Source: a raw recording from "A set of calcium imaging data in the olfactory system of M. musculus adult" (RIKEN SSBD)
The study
In vivo two-photon GCaMP imaging (Olympus FV1000; variant not recorded) of the adult mouse olfactory system, from sensory neurons to mitral/tufted (M/T) cells. The collection compares activity during natural breathing, artificial sniffing or continuous airflow, and during odors at several dilutions.

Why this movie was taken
It is one trial of an odor series, with a continuous-airflow counterpart. It shows olfactory bulb M/T cells (dendrites in glomeruli, inferred). From labels and signals, the odor is benzaldehyde 1:1000 and the airflow periodic, one artificial sniff per 0.6 s. Stimulus times are not recorded; first onset of six is inferred at about 48 s. Both panels show the same 509 x 24 µm strip, 0.66 µm per pixel. Top: fluorescence in gray, fixed contrast. Bottom: dF/F against the mean of 41-46 s; black no change, red +30%, yellow +80%, white +150% or more, blue -25%, cyan -50%. The 188 frames, 0.106 s apart (each the mean of 3 scans), cover 41.0-60.8 s of a 315 s recording, so only the first presentation. The map is blurred by 4 µm and detector offset is not subtracted. There is no motion or bleaching correction.

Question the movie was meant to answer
Does fluorescence along the strip change with the sniff cycle or around the inferred odor time, and if so where, when and in which direction?

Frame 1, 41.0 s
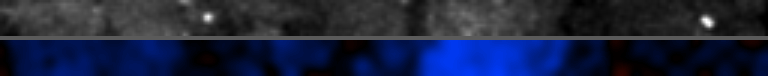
The strip crosses the glomerular layer of the olfactory bulb, where axons of sensory neurons sharing one odorant receptor converge and release glutamate onto the apical dendritic tufts of mitral and tufted cells. GCaMP in these M/T cells reports calcium entering with synaptic drive and spikes, while periglomerular and other local interneurons, unlabelled here, can inhibit the same tufts. In other work, airflow alone can drive this circuit, mainly because olfactory sensory neurons respond to pressure changes in the nose [PMC8007577], so each sniff can produce a calcium cycle without odor. The experiment asks how that rhythm, here one artificial sniff per 0.6 s, changes when benzaldehyde arrives, inferred at about 48 s.

At this pre-odor moment one tuft territory, about 95 µm wide and so probably a single glomerulus, sits roughly 20% below its own 41–46 s mean. The broad tuft region at the far end of the strip and the tufts between the two are also down, by only about 6–8%, while the dim neuropil beyond the large glomerulus is at baseline. Because the mean includes active phases, this is probably the trough between sniff-driven responses rather than odor inhibition. The unequal dips, and their absence next to the large glomerulus, argue against a whole-field focus shift, but one frame cannot establish a rhythm. Two compact bright spots, perhaps somata or processes cut in cross-section, show little change.

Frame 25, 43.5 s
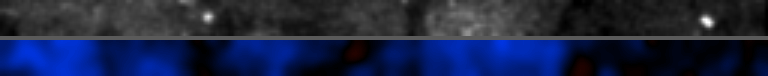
The M/T tufts are already cycling with the airflow, before any inferred odor. The large glomerulus swings between about 20–30% below its mean and about 30% above it on every cycle, so the opening dip was indeed a trough. Tufts at the far end of the strip and between the two cycle as well, more weakly. The neuropil beyond the large glomerulus and the two bright spots stay nearly steady, which argues against a whole-field focus shift.

The peaks recur every 0.6 s, and the far-end tufts lag the large glomerulus. They are still at baseline when the large one is already up (41.8 s), and still raised when the large one has returned (42.7 s). Different receptor inputs or local inhibition could probably set such latencies. Each sniff likely triggers glutamate release and calcium entry; calcium falls again before the next sniff, though without an airflow-free baseline complete clearance is unproven.

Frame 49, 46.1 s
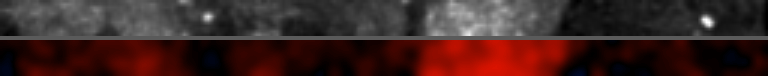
The M/T tufts are still following the airflow with little drift in strength, as expected before any odor. The large glomerulus again swings from about 26% below its mean (45.2 s) to about 22% above (44.4 and 46.1 s), on the same 0.6 s cycle and with the same lead. At 45.7 s it is back at its mean while the far-end tufts are raised, whereas at 46.1 s it is near its peak and they are only slightly up. Across the pre-odor cycles the far-end tufts trail it by about 0.07 s, less than one frame.

The weaker tufts in between are intermediate rather than locked to the far end: those bordering the dark gap follow the large glomerulus within about 0.02 s, and those nearer the far end by about 0.05 s. A dark gap divides the far-end neuropil, so it may be two glomeruli, which share the same lag. Probably the lagging receptor neurons are recruited later in the sniff, or periglomerular inhibition delays their tufts; unlabelled interneurons cannot be tested here. The neuropil beyond the large glomerulus and the two bright spots remain steady.

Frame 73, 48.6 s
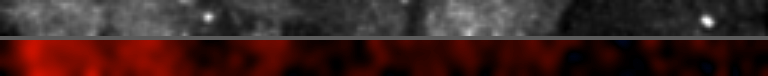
The M/T tufts are still following the airflow, and no clear odor response stands out by 48.6 s, about 0.6 s after the inferred onset. The moments before and after 48 s fit one unbroken 0.6 s rhythm. The large glomerulus peaks first (46.1 s), both regions are high together (47.4 s), then the far-end tufts stay about 20% up while the large one falls back toward its mean (48.6 s). The present contrast is therefore the familiar short lag, not odor suppressing one glomerulus and exciting the other. The outer far-end half makes one slightly stronger peak at 48.0 s (about +29%), but it is back on its usual cycle at once. Odor may not have reached the receptor neurons, or its early effect may be hidden within the sniff response.

The far-end tufts swing about one third less than the large glomerulus, mainly because they dip less. Weaker or later airflow drive could explain this, but percentages depend on each region's own mean, so they cannot rank airflow sensitivity. The inner and outer far-end halves rise and fall together, so timing alone gives no sign yet of separate inputs.

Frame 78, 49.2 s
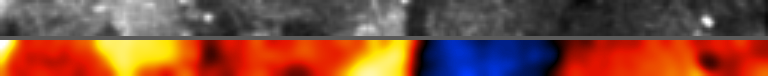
The M/T tufts now break from the airflow rhythm in a way that fits odor arrival. All regions first fell into the usual trough (48.8 s). Then, at 48.9 s, calcium rose at the outermost tip of the far-end region and along the cleft between its two halves. Within about 0.2 s the inner far-end half and the tufts bordering the dark gap had passed +80%, well above any earlier sniff peak. The previously steady neuropil beyond the large glomerulus joined last, at about +40% and with no rise yet at 49.0 s. Stronger glutamate release from benzaldehyde-sensitive axons probably drives this, and the different amplitudes and onsets strengthen the case for separate glomeruli.

The large glomerulus, due to peak near +20% around 49.1 s, instead stays about 15% below its mean, only partly recovered from about −30%. This suggests suppression or delay of its sniff response, through interglomerular inhibition or weaker sensory input; one cycle cannot distinguish these. In other work, suppressed M/T calcium nearly always went with reduced glutamate input [PMC8059884], so weaker input deserves equal weight. Opposite changes across sharp borders argue against a focus shift.

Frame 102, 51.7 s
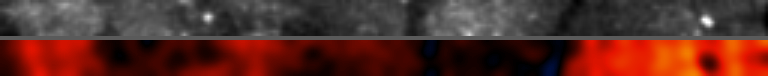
The M/T response has split into a brief burst and a sustained component. In the neuropil beyond the large glomerulus the burst crests one frame later, at 49.3 s, with its centre near +95%. It collapses to about +25% by 49.6 s, rebounds to about +60% at 49.9 s, roughly one sniff after the first crest, and then holds at about +35–50%. So the drive there starts as sniff-spaced bursts before becoming sustained, as tonic glutamate input can be in other work [PMC8059884]. The far-end and gap-bordering tufts lost their large rise within 0.4 s and fell to or below their means by 50.0 s. Fast feedback inhibition, or a drop in receptor-neuron release, could probably cut it short.

The large glomerulus fell to its deepest trough (49.5 s, about −36%), then made a reduced second sniff response that only reached its mean (49.7–49.8 s). Its third was full size (50.3 s, about +25%), and it swung from +33% (50.8 s) to −26% (51.3 s). Its suppression was therefore transient: one sniff response nearly lost and the next lowered. The inner far-end half lost most of its rhythm, staying about 10–20% down while the outer half rose (50.4 s), and regained its mean at about 51.0 s, further supporting two glomeruli. The tuft between the inner half and the dark gap now overshoots on each sniff, to about +35–40% at its core.

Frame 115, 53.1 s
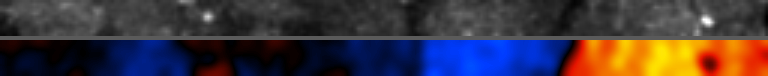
The M/T tufts on most of the strip have gone back to following the airflow, while the neuropil beyond the large glomerulus keeps accumulating calcium. Its centre climbs from about +50% to nearly +80% by 53.1 s and does not fall in its neighbour's troughs, so the sustained component is a slow ramp. Persistent benzaldehyde input could sum across sniffs there, perhaps helped by slow glutamate receptors or slow calcium removal; the M/T network could also hold itself active after odor has gone. The bright spot inside it changes far less and keeps its position, arguing against movement.

The large glomerulus swings fully again, from about −20% (52.4, 53.1 s) to +27% (52.6 s), on its pre-odor timing, which supports transient suppression. The outer far-end half still lags, staying about +30% at 52.9 s when the large glomerulus is near its mean. Its sniff swing is no larger than before odor but rides on a baseline raised by about 15%, a second, weaker sustained component. The inner half swings between about −10% and +15–20%, close to its pre-odor range, so its dampening after the burst has largely eased. The tuft between it and the dark gap is boosted most, reaching about +50% at 52.2 s.

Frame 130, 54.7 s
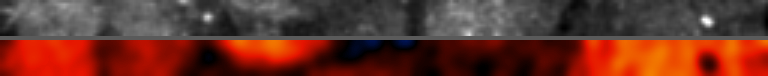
The slow calcium ramp beyond the large glomerulus is turning over, and a small sniff-timed ripple now shows on it. Its centre crests near +80% at 53.1 and 53.6 s, dips in between, crests a little lower at 54.2 s and is down to about +50–55% by 54.7 s. The crests fall when the other tufts are in their troughs, one every 0.6 s, so part of the present fall is the ripple's low phase. Benzaldehyde drive is probably waning as odor leaves or receptor neurons adapt; without the stimulus offset time, these cannot be separated. The underlying decline fits gradual calcium removal or lingering input.

The other M/T tufts follow the airflow. The large glomerulus swings from about −20% (53.1, 53.6 s) to about +25–30% (53.9 s). Its present value, near +6%, fits the falling phase of the 0.6 s cycle rather than weakened rhythm, while the far-end tufts, with their usual lag, are still raised. The inner far-end half reaches about +25–30%, above its pre-odor peaks, so no dampening remains. The tuft between it and the dark gap still rises most, to about +40–50%, yet returns near its mean between sniffs. Residual odor input or reduced inhibition could boost each sniff response there.

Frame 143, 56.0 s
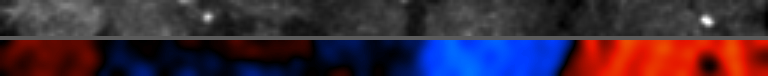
The slow benzaldehyde-associated calcium signal is now fading beneath its sniff-timed ripple, while the other M/T tufts follow the airflow. Neuropil beyond the large glomerulus rises to about +70% at 54.9 s, in its neighbour's trough, but that crest is lower than the earlier ones. It then falls to about +50–55% (55.1–55.4 s) and +40% (55.6–56.0 s), still well above baseline. Receptor-neuron adaptation or odor clearance, with slow calcium removal, could probably explain the decline. The recurring rise when the other tufts are low suggests a weak, differently phased sniff response, or relief from inhibition that the active tufts impose.

The large glomerulus still swings, from about −22 to −27% (55.4, 56.0 s) to +20% (55.1 s). At 55.8 s it is near its mean while the far-end tufts are up, so their lag outlasts the odor response. The outer half still rides on its raised baseline, peaking near +35%, and the inner half reaches about +30%. The tuft beside it again rises to about +40% at its core, so its boosted sniff response recurs.

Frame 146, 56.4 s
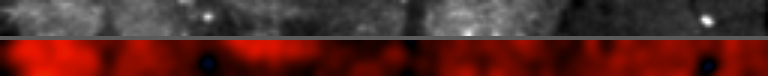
The M/T tufts run through the rising half of another sniff response, while the benzaldehyde-associated signal beyond the large glomerulus drops sharply. The large glomerulus climbs from about −27% to roughly +11% by 56.2 s and then levels off. The outer far-end half is still falling at 56.1 s and climbs to about +30% by 56.4 s, so its lag persists. The inner half and the tuft beside it rise too.

The neuropil beyond the large glomerulus holds at about +35–40% through 56.1 s, then falls to about +20% by 56.4 s as its neighbours rise. This is the low phase of the same opposite-phase ripple, deeper here relative to the shrinking signal. Lateral inhibition by airflow-driven glomeruli or differently timed receptor input could probably produce it. A fall this quick cannot by itself show how fast the underlying signal decays. Both bright spots keep their positions, so movement is an unlikely cause.

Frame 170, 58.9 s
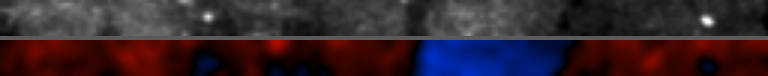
The benzaldehyde-associated signal is still fading in the neuropil beyond the large glomerulus, and the decline is stepped by its sniff-timed ripple. It rebounds from about +18% to +30% (56.8 s), drops to about +10% (57.6 s), rises to about +20% (58.5 s) and is now near +10%. Slow calcium removal or lingering input could still set the underlying decay.

Arranged on a 0.6 s cycle, this neuropil is high when the far-end tufts are low. Its crest follows the large glomerulus's trough by less than 0.1 s, so it is close to an inverted copy of either neighbour. Such a short offset cannot exclude inhibition driven by the large glomerulus, acting with a delay; later-driven interneurons or differently timed receptor input remain alternatives.

The large glomerulus still swings, from about +18% at most to −27%, and is now on its falling phase. Its peaks are lower than before odor. The outer far-end half has lost much of its raised baseline, its peaks falling from about +35% to +20–25%, and the inner half matches it at 57.6 s. The bright spots stay nearly constant, making movement an unlikely source of the ripple.

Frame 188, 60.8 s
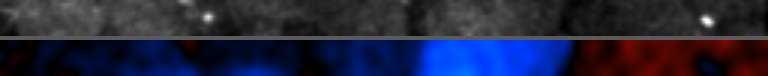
The M/T tufts end this stretch still following the airflow, with only a remnant of the benzaldehyde-associated signal. The large glomerulus swings from about +9–14% (59.2, 60.5 s) to about −27% (60.2, 60.8 s), and the far-end tufts are still raised at 59.5 s when it is already down, so their lag is intact. Its swing is about one fifth smaller than before odor, because its peaks are lower. Receptor-neuron adaptation could reduce its sniff responses, but a slight decline was already under way before odor, so bleaching or slow drift may contribute.

The neuropil beyond it has levelled off at about +5–15%. It is highest at 60.2–60.3 s, when the other tufts are low, so a weak opposite-phase ripple persists. Lingering input, slow calcium removal or baseline drift could explain the remainder. The tuft beside the inner far-end half still reaches about +30–35%, so its boosted sniff response has not ended.

At 59.2 s the outer half is up while the inner is still slightly down. The mismatch is small, but it still favours two glomeruli.

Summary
Olfactory sensory axons release glutamate onto M/T tufts in glomeruli, and GCaMP reports the resulting calcium. From 41.0 to about 48.8 s, the tufts cycled once per 0.6 s sniff. The large glomerulus swung from about −27% to +23%, and the far-end tufts followed by about 0.07 s. From 48.9 s, in a pattern fitting benzaldehyde arrival, the responses diverged. The inner far-end half and tufts bordering the gap exceeded +80% by 49.2 s, then returned to or below their means by 50.0 s. The large glomerulus nearly lost one sniff response, made a lowered second one at 49.7 s and was back at full size by 50.3 s. The previously steady neuropil beyond it burst to about +95% at its centre at 49.3 s, burst again more weakly at 49.9 s, then ramped to nearly +80% at 53.1–53.6 s and faded, with a sniff-timed ripple, to +5–15% by 60.8 s. The outer far-end half kept its usual swing on a baseline raised by about 15% for several seconds. Different receptor inputs, adaptation and local inhibition probably shape these differences, but none was measured here.

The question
The movie answers it largely. Fluorescence oscillates before odor, most strongly in the large glomerulus (trough 41.0 s, peak 46.1 s), with a lag at the far end (48.6 s). In the continuous-airflow counterpart this rhythm is nearly absent, so sniff pulses drive it. Around the inferred odor time, fluorescence rises briefly in the far-end and gap-bordering tufts (49.2 s), stays low in the large glomerulus (49.2, 49.5 s), and bursts and then rises for seconds in the neuropil beyond (49.3, 53.1, 56.0 s), nearly fading by 60.8 s. The counterpart shows the same regional pattern: two bursts about 0.6 s apart, a dip of about 18% in the large glomerulus, then a ramp. Opposite directions across sharp borders and bright spots that hold their positions make movement an unlikely main cause. Attribution to benzaldehyde remains inferred: stimulus times are unrecorded, each trial shows one presentation, and neither is odor-free. Because baseline includes sniff responses and detector offset, percentages are poor measures of absolute activity.

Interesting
1. Neighbouring glomeruli hold slightly different sniff phases, with tufts in between intermediate, and the far-end lag survives the odor response. This could reflect receptor-specific airflow sensitivity or inhibitory delay. The lag is fairly certain although shorter than one frame, its cause unknown. Test with recorded airflow, faster imaging, calcium imaging of receptor axons and local GABA block.

2. The large glomerulus is suppressed for about one to two sniffs as its neighbours burst, and recovers while the neuropil beyond it is still ramping. Brief interglomerular inhibition could do this, as could reduced receptor input; elsewhere M/T suppression nearly always came with reduced glutamate [PMC8059884]. Its recurrence under continuous airflow makes the event fairly certain; confidence in the mechanism is low. Test across all six presentations, with glutamate imaging and silencing of periglomerular or short-axon cells.

3. The slow ramp peaks seconds after the bursts, also under continuous airflow, so it does not need sniff pulses and may outlast the odor itself. From about 53 s it carries a ripple that crests when the other tufts are low (53.1, 54.9, 56.8, 58.5, 60.2 s), absent before odor and not clear under continuous airflow. Odor may expose differently timed input or inhibition. Confidence in the ripple is moderate, in its cause low. Test with recorded odor timing and sniff-phase averaging across repeats, with motion correction.

